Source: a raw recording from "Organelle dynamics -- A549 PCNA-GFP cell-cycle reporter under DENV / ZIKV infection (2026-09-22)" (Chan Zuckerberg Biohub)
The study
Live A549 human lung adenocarcinoma cells, endogenously tagged with PCNA-GFP (a cell-cycle reporter that marks DNA replication foci in S phase), were left uninfected (well C2) or infected with dengue (C3) or Zika virus (C4) at MOI 5, with 70,000 cells seeded per well. They were imaged in 3D on the mantis label-free and light-sheet microscope.

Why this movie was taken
It is one of 28 fields of the dengue well, collected to follow cell-cycle state and cell morphology during infection; it was not chosen for what it shows. Left panel: PCNA-GFP fluorescence (white). Right panel: label-free phase of the same field, one plane. 91 frames, 30 min apart, from 3 h to 48 h after infection; 0.227 µm per pixel. Virus was added before filming began. No channel reports which cells are infected. The fluorescence is a projection that may not span the cells' full depth, shown at fixed contrast with gamma 0.55; the brightest parts can saturate. Bleaching, drift and focus are uncorrected. Fields of one well can overlap, so they are not independent replicates.

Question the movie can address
In a culture exposed to dengue virus, how do the PCNA-GFP signal and its pattern in nuclei, and the cells' shape, number and behaviour, change or stay the same over time?

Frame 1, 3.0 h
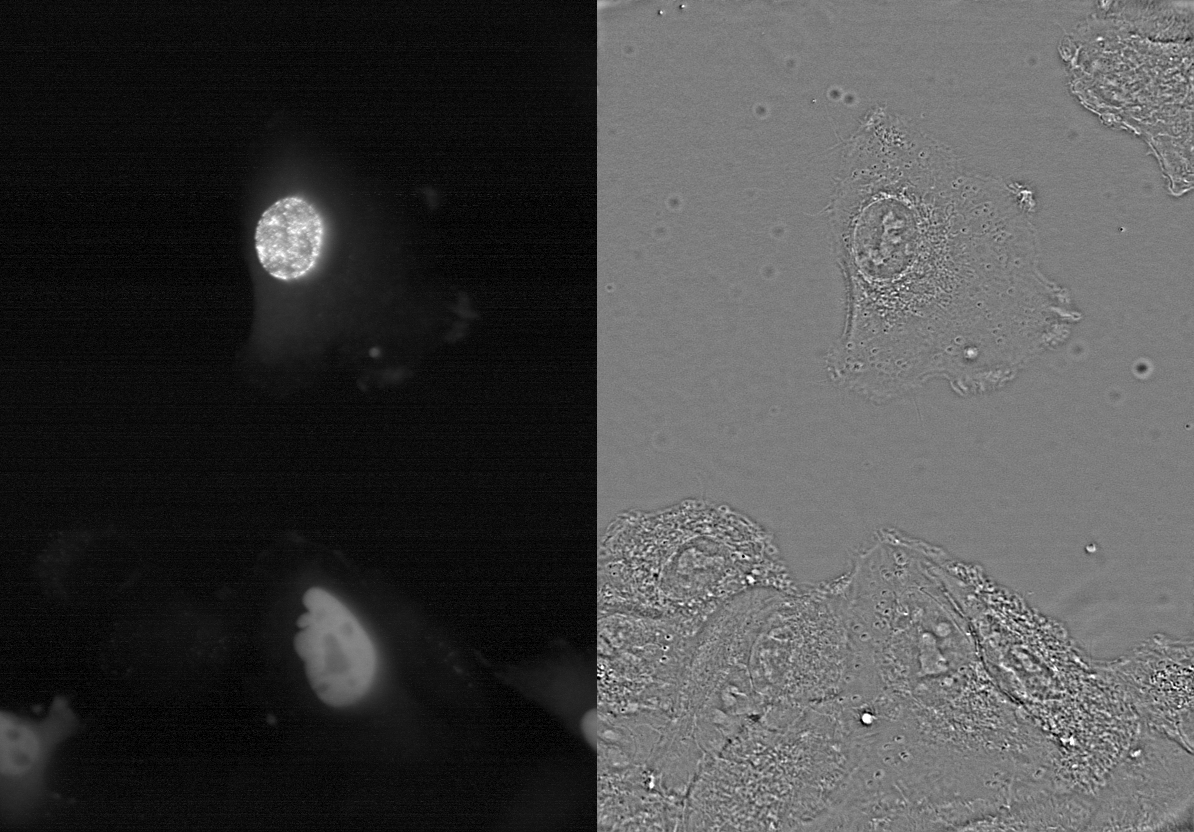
These are A549 lung adenocarcinoma cells whose PCNA, the sliding clamp that holds DNA polymerase on its template, carries GFP. In G1 and G2, PCNA is spread through the nucleoplasm; in S phase it gathers at replication sites, and the pattern of foci changes as early- and then late-replicating chromatin is copied. Dengue is a positive-strand RNA virus that enters by endocytosis and replicates on ER membranes in the cytoplasm, so it does not need host DNA synthesis. The movie asks whether cycling, shape and survival change in the exposed culture.

At 3 h, incoming genomes would at most be at early translation and replication, and no cell here can be called infected. The isolated, broadly spread cell is in S phase: bright PCNA foci fill its nucleus and also line the nuclear edge, which suggests mid S. In the cluster below, one large nucleus, lobed along one side, holds smooth PCNA that spares the nucleoli, so it is outside S, in G1 or G2. Several neighbours have clear nuclei in phase but almost no GFP; they probably express little tagged PCNA, through low tagging or a non-cycling state. All the cells are flat and attached, with none rounded for mitosis or visibly dying.

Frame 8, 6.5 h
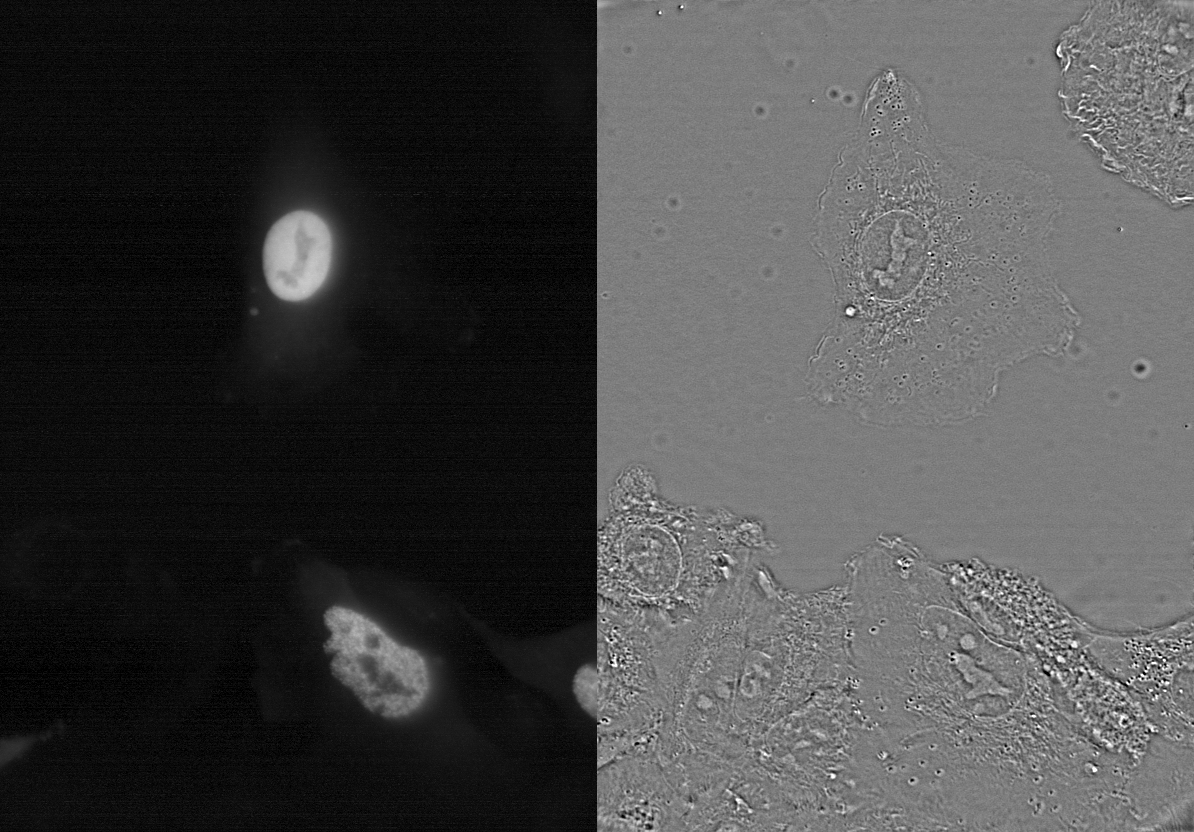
Cells exposed to dengue are still moving through the cycle at different phases. The isolated cell completes replication: its many PCNA foci give way by 5.0–5.5 h to fewer, coarser ones, the late-S pattern of clamps on late-replicating heterochromatin, and by 6.0 h PCNA is smooth outside the nucleoli. Released from chromatin, it still fills the nucleus, so the cell has entered G2. The lobed nucleus goes the other way, staying smooth through 4.5 h and filling with fine foci by 5.0 h as origins fire; it was therefore in G1 earlier, not G2.

The narrow, nearly GFP-dark neighbour beside it rounds up at 4.0 h, holds a metaphase plate at 4.5 h and by 5.0 h is two granular cells that elongate and respread, a completed division. At least in that cell, dim GFP reflects low tagged PCNA, not cycle exit. Two other GFP-dim cells are probably mitotic too: one low in the cluster, retracted at 3.5 h, and one at the field edge that rounds on retraction fibres at 4.0 h, blebs at 4.5 h and is flattening by 5.0 h. No arrest or death is visible, but infection status remains unknown.

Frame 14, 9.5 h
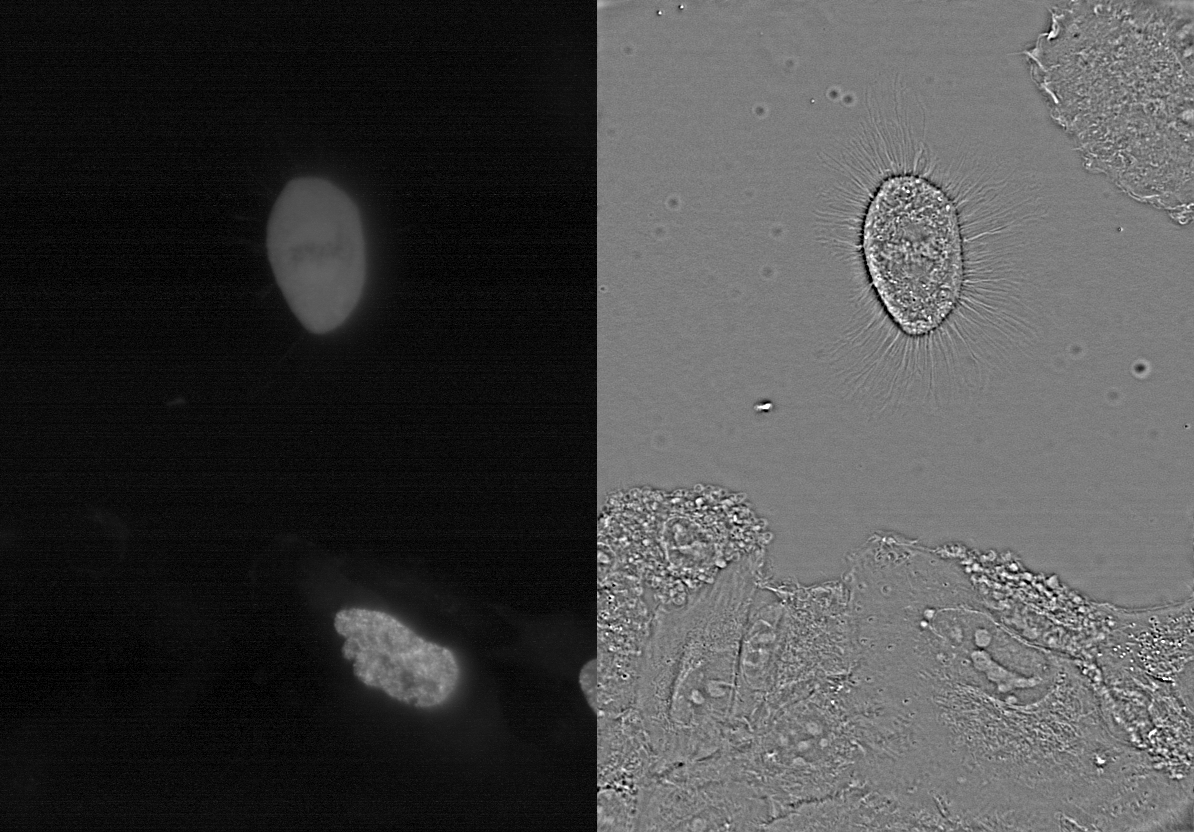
The isolated cell completes G2 and enters mitosis, so S exit led to division rather than arrest. Its PCNA stays smooth and nuclear, sparing the nucleoli, through 9.0 h while the cell remains spread. By 9.5 h the envelope has broken down: PCNA fills the rounded cell and is dimmer, largely because it is diluted into the cytoplasm. A band that excludes PCNA crosses the short axis, the condensed chromosomes at a metaphase plate. Retraction fibres still anchor the cell to its former footprint. G2 thus lasted roughly 3 h.

A GFP-dim cell at the cluster's edge also divides. It contracts at 7.0 h, is round with a metaphase plate at 7.5 h, and by 8.0 h is two blebbing daughters split by a cleft, each with a re-formed nucleus by 8.5 h. The lobed nucleus is still replicating after at least 4.5 h, its foci now clumpier and its nucleoli less cleanly spared, consistent with progress toward mid S. Dengue exposure has not visibly blocked mitosis here, but these cells may be uninfected.

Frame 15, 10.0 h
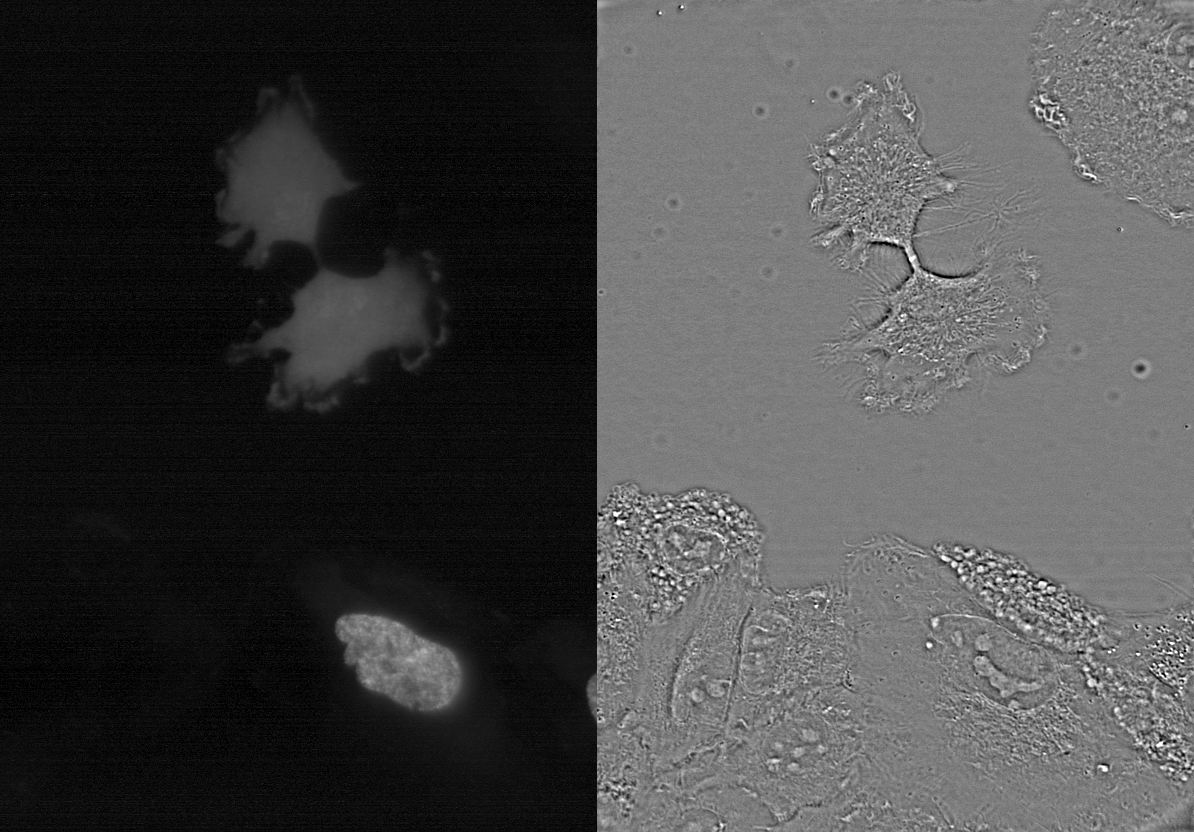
The isolated cell completes chromosome segregation and furrowing within one 30 min interval, so its metaphase plate was not held by a lasting checkpoint arrest. Two daughters now lie along the former long axis, perpendicular to the plate, joined by a thin intercellular bridge. The bridge means that abscission, the final cut, is not finished. Both daughters are already flattening, with ruffled lamellipodia at their outer edges and some of the mother's retraction fibres remaining; these fibres probably guide respreading.

PCNA still fills both cytoplasms, and the chromosome-excluding band is gone. A faintly brighter patch in each daughter, on the side toward the bridge, may be a re-forming nucleus starting to import PCNA, but clear nuclei are not yet resolved. The lobed nucleus remains in S phase, its pattern little changed. This cell has gone from S phase through division after dengue exposure, though it may be uninfected.

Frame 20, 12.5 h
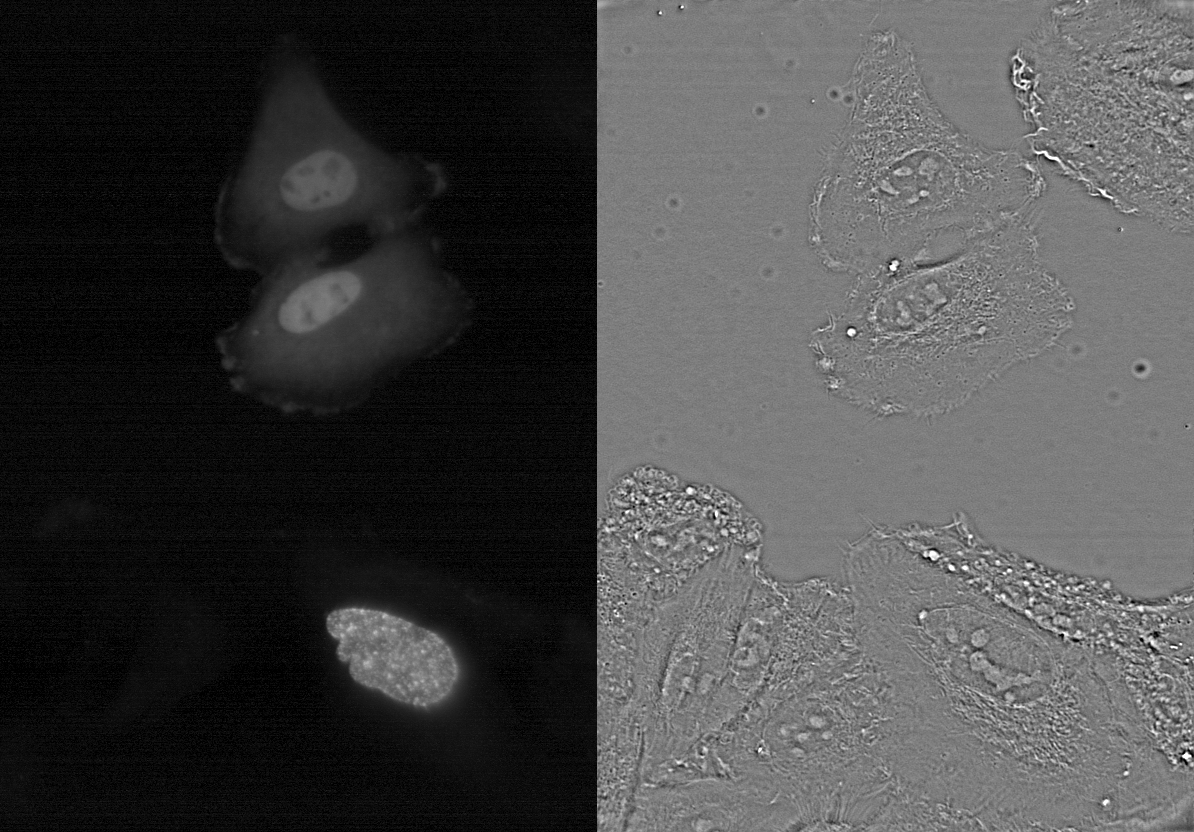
Both daughters rebuild their nuclei and enter G1. By 10.5 h PCNA is concentrated inside a new envelope in each, showing that nuclear import has resumed less than an hour after metaphase. The nuclei then enlarge and turn smoothly oval while PCNA declines in the cytoplasm, though a substantial pool remains there. Dark gaps in PCNA match nucleoli re-forming in phase, and the absence of foci fits G1, before origins fire.

The daughters respread and broaden toward each other, nearly closing the gap between them. Fine strands still span it at 11.5–12.0 h. These may be the remaining bridge or retraction fibres, so the time of abscission is uncertain.

The lobed nucleus is still in S phase after at least 7.5 h. Its blotchy PCNA resolves by 12.5 h into discrete bright foci, probably the move toward later-replicating chromatin. The granular cell beside it elongates and flattens rather than dying. Cycling continues, with infection status still unknown.

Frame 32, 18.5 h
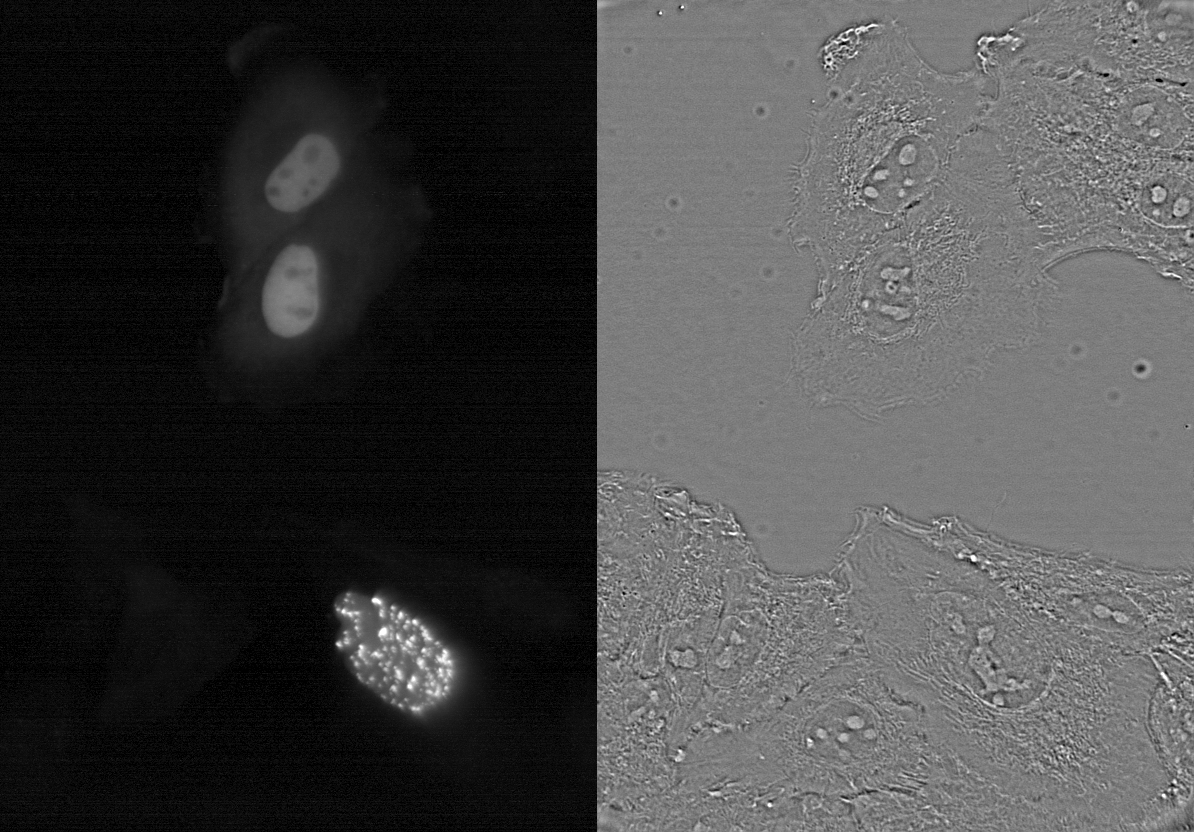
The large lobed nucleus moves from mid to late S phase. PCNA traces the nuclear edge and fine interior sites at 14.5–15.5 h, then gathers into coarser foci by 17.5 h. By 18.5 h it forms large, very bright clusters with little signal between them, as clamps concentrate on late-replicating heterochromatin. Replication has now lasted at least 13.5 h, longer than the roughly 8 h common in cultured human cells. The nucleus has grown from about 330 to 500 µm², against about 300 µm² for the isolated cell's nucleus late in its cycle, so it may carry extra DNA; replication stress is also possible, and a viral effect cannot be assigned. The fork programme nevertheless advances, so S phase is slow rather than arrested.

Both daughters remain in G1 more than 8 h after division, with smooth PCNA and clear nucleolar gaps. Their cytoplasmic signal falls, probably through continued import and thinning as they spread, though bleaching may contribute. Transient ruffles show active motility, while a migrating neighbour makes contact by about 16.5 h. At the cluster's edge a GFP-dim cell rounds at 13.0 h, blebs at 13.5 h and flattens again by 14.0 h, probably another division. No death is visible.

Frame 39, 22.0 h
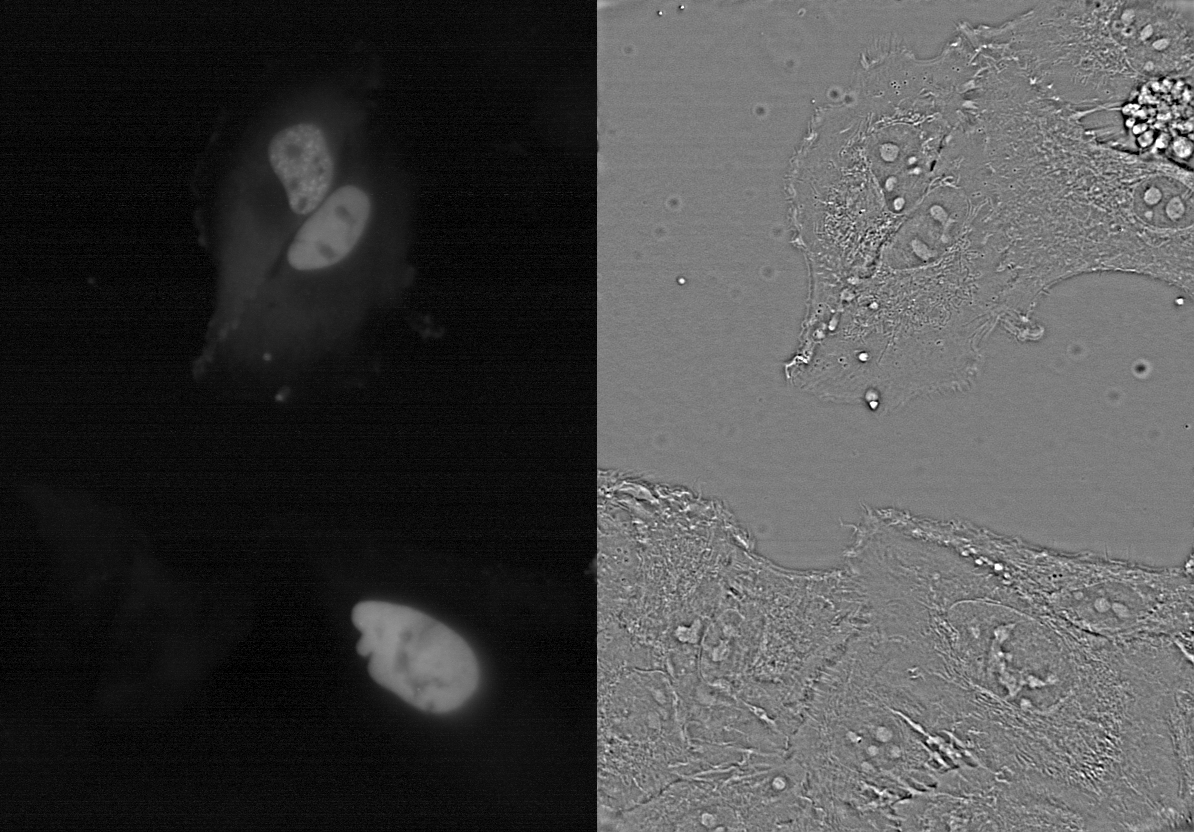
The lobed nucleus completes its prolonged S phase and enters G2. Its brilliant late-S clusters collapse to a few residual foci by 19.0 h and are gone by 19.5 h, leaving smooth PCNA outside the nucleoli as clamps come off finished DNA. Replication took about 14 h: slow, but not permanently blocked. At 22.0 h the cell is still flat, about 3 h into G2.

The sisters fall out of step. The upper daughter's PCNA is smooth at 18.5 h and broken into distinct fine foci by 19.0 h, so it enters S phase abruptly, about 9 h after division, and keeps its foci to 22.0 h. Its sister stays smooth, still in G1, although their nuclei now nearly touch. Such sister differences are common without infection.

Among the GFP-dim neighbours, one that was flat with an intact nucleus at 21.5 h is a rounded mass of grape-like blebs at 22.0 h, with fibres beside it. This suggests apoptosis, driven by actomyosin contraction, though blebbing mitosis is possible. A link to dengue cannot be established.

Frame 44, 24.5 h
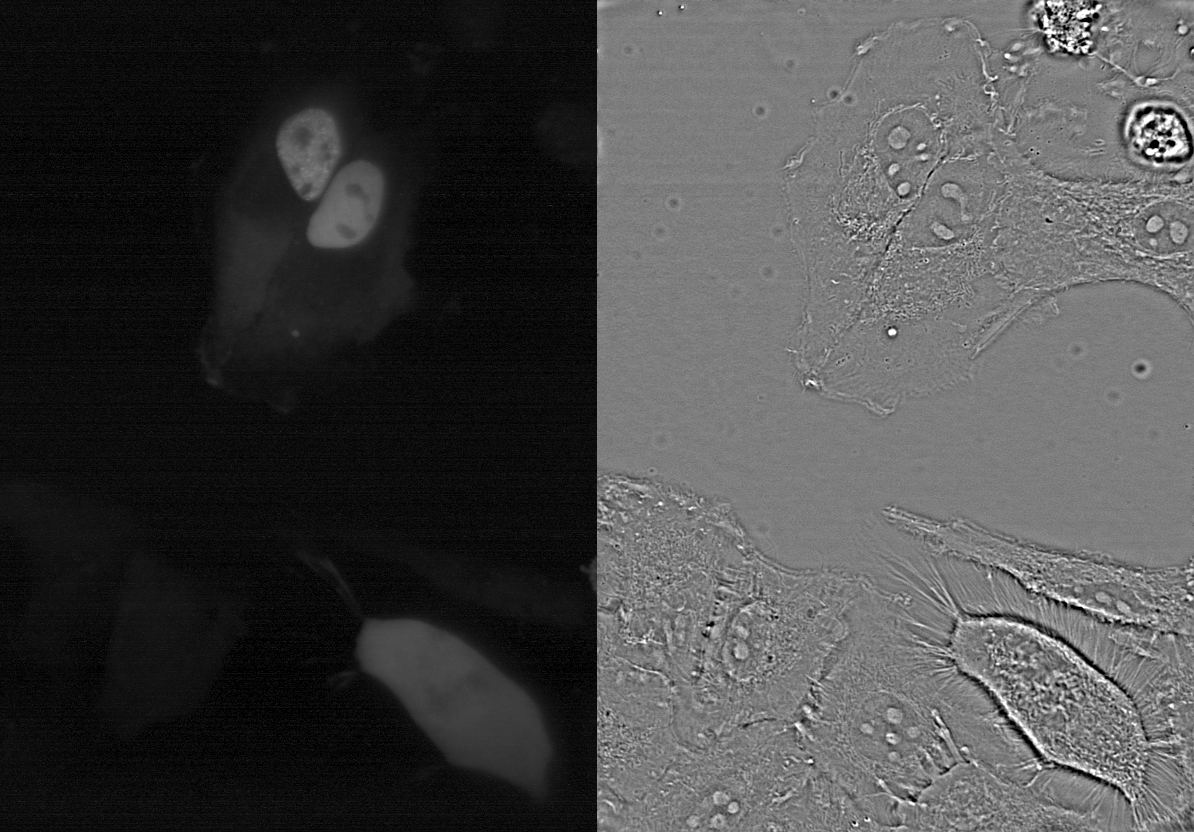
The lobed nucleus's cell leaves G2 and enters mitosis, so its 14 h S phase delayed division without preventing mitotic entry. Its PCNA remains smooth and nuclear through 24.0 h. By 24.5 h envelope breakdown has released PCNA throughout the cell, diluting it, while the cell contracts onto a dense fringe of retraction fibres. It is still elongated, with only a faint central zone excluding PCNA and no clear metaphase plate, so it is probably in prometaphase. G2 lasted about 5 h, longer than the other cell's 3 h.

The upper sister remains in S phase, with mottled PCNA foci, while the lower is still smooth and in G1 about 14 h after division.

A second GFP-dim neighbour now dies beside the first blebbing cell. It is still flat with a clear nucleus at 22.5 h, but by 23.0 h it has contracted into a blebbing body that sheds clusters of blebs, while the first body shifts aside and compacts. Neither shows a metaphase plate or respreads by 24.5 h, so two separate cells probably died about an hour apart, rather than one cell dividing. Dengue's role is unknown.

